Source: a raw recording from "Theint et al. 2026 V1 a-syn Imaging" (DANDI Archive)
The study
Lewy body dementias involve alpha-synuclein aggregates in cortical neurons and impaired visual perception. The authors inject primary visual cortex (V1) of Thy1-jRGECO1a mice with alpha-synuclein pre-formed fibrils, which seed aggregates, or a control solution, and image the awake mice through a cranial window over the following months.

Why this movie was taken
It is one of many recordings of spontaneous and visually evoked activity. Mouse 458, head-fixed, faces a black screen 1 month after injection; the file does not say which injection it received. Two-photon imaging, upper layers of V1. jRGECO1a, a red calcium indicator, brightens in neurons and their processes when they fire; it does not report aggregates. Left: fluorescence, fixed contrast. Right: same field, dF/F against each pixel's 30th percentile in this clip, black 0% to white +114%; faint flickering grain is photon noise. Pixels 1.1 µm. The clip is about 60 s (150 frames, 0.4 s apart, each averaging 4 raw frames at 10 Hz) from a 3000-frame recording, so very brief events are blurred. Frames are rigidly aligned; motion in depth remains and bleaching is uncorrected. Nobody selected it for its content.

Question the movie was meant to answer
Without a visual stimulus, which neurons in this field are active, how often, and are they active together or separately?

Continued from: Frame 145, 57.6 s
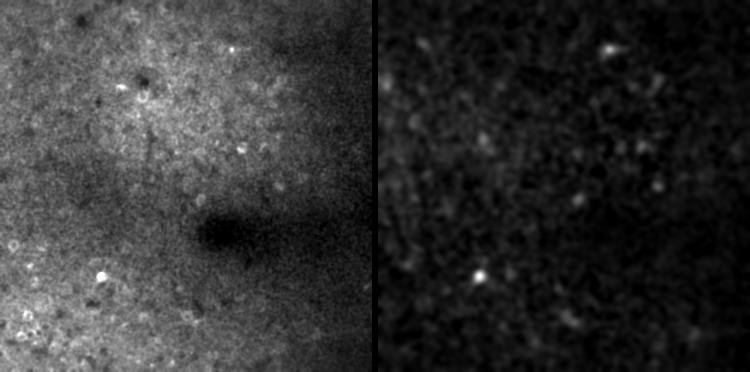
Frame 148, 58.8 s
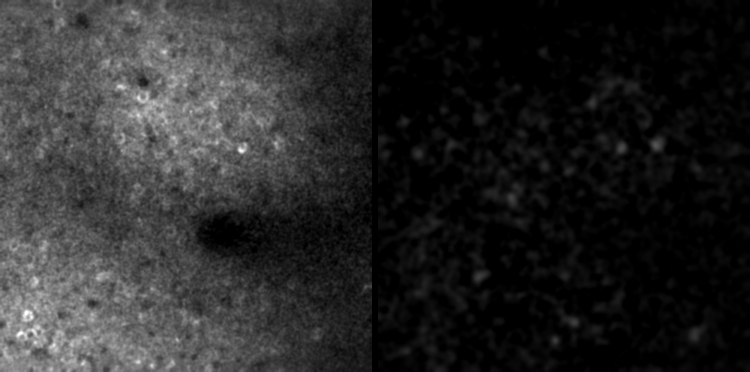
The neurons pass activity through a quick sequence of mostly separate transients, then quieten as the diffuse drive fades. The intensely active soma near the lower-left cluster stays bright through 58.0 s, suggesting continued spiking, while the upper-field cell active beside it at 57.6 s is already gone. Another upper-field soma and one in the lower field peak at 58.0 s; the latter is not the recurring lower-edge cell, which stays at its resting level. By 58.4 s the lower one has faded and the upper one has weakened, while a left-side soma and a compact upper-field spot flare on nearly baseline neuropil, so these late signals don't need a broad drive.

At 58.8 s only a faint pair above the vessel shadow stands out. The cluster rings and the ring beside the small dark spot are clear, supporting a real lull. The brightest soma loses about three-quarters of its signal by 58.4 s. That is within what calcium clearance allows, since jRGECO1a in Thy1 mice halves in about 0.11–0.18 s once firing stops (PMC6181368), so its spiking probably ended soon after 58.0 s.

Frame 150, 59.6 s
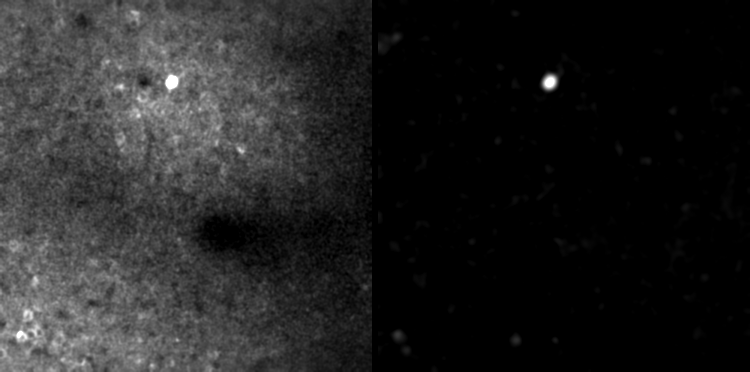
A single neuron fires strongly while the surrounding network falls to one of its quietest states, so this burst needs no visible field-wide drive. The soma just right of the small dark spot, a former trio member, is clearly active by 59.2 s and brighter by 59.6 s, suggesting continued spiking. Its trio partners stay low, so the group is loose rather than fixed. One of the pair above the vessel shadow fades by 59.2 s and the other by 59.6 s, when a lower-left cluster cell and one near the bottom edge are faintly raised. Neuropil ends about 8% below baseline while the cluster rings and other fixed structure stay in register, so the drop is probably a real loss of diffuse activity.

Over this minute, strong bursts are sparse and mostly staggered. Of about a hundred somata that could be followed, most show one or two clear transients and about a third show three or more. Yet they are not independent: the number active at once varies more than shuffled timing would give and rises and falls with the neuropil. Movement in depth is clear only around 3–7 s, with a brief slight shift near 14.4 s.

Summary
V1 pyramidal neurons admit calcium when they spike, and jRGECO1a reports it in somata and in neuropil, the mesh of dendrites and axons. Without a stimulus, recurrent input and behavioural state probably drive most firing. At 0.0 s a lower-edge soma was fading from a burst, the first of several. Different cells then took turns, with quiet spells near 2.4, 30.4, 35.6, 53.6 and 59.6 s. Between them, neuropil rose across the field at 15.2, 20.8, 25.6, 31.6–33.6, 38.4, 43.6, 52.4 and 57.6 s, by up to about 14%, usually with more somata active. In the strongest episode, at 32.4–33.6 s, large transients peaked one after another. Three scattered cells were active together at 43.2 s and, more weakly, at 48.8 s. At 59.6 s one soma fired strongly in a quiet network. The brain shifted in depth at about 3–7 s and slightly near 14.4 s; otherwise fixed structure stayed largely in register.

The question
The movie answers most of this for one minute. Which: at least a hundred somata scattered across the field showed transients, but typically about 6 of 108 followed were active at once. How often: most showed one or two clear transients (above 50%) and about a third three or more; the cell right of the small dark spot, the lower-edge cell and one above the vessel shadow had eight or nine. Together or separately: both. Peaks were usually staggered, as at 12.0–13.6 and 32.8–33.6 s, and some cells fired alone (28.0, 59.6 s). Yet the number active at once, up to 20 of 108, varied more than when each cell's timing was shuffled, and followed the neuropil (correlation 0.69). This held outside the shifted period, and two other clips, one from this mouse and one from another, showed similar coupling. So a shared drive seems to raise the chance of firing without locking spikes into a field-wide synchronous burst. Averaging over 0.4 s blurs exact timing and hides single spikes.

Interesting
1. Neuropil sometimes rose before many somata fired strongly (15.2, 31.6 s), and on average the somatic count stayed related to neuropil one frame later. Diffuse input, perhaps with arousal, may reach dendrites and axons first and move some cells to threshold. In mouse V1, neuropil is coherent over at least 200 µm and single cells follow it loosely (PMC5519560). I am fairly sure of the coupling, not its cause. Record pupil and running.

2. The lower-edge and compact cells overlapped at 12.0, 43.2, 48.8 and 52.4 s, more than any time-shift of one trace would give (correlation 0.56). But each also fired alone (29.2 and 54.4 s), and I chose the pair after seeing it. They may belong to a loose ensemble, as found in spontaneous V1 activity elsewhere (PMC8376248). Confidence is moderate to low. Test all pairs over the 3000 frames, then stimulate one optically.

3. Several lower-left cluster cells stayed bright with mostly small dF/F, though some flared. They may express more indicator, hold higher resting calcium, be stressed, or store indicator in lysosomes, which raises baseline and lowers dF/F (PMC4846379). I am fairly sure of the brightness, not its cause. Measure resting calcium by lifetime imaging, then stain for LAMP-1 and phosphorylated alpha-synuclein.

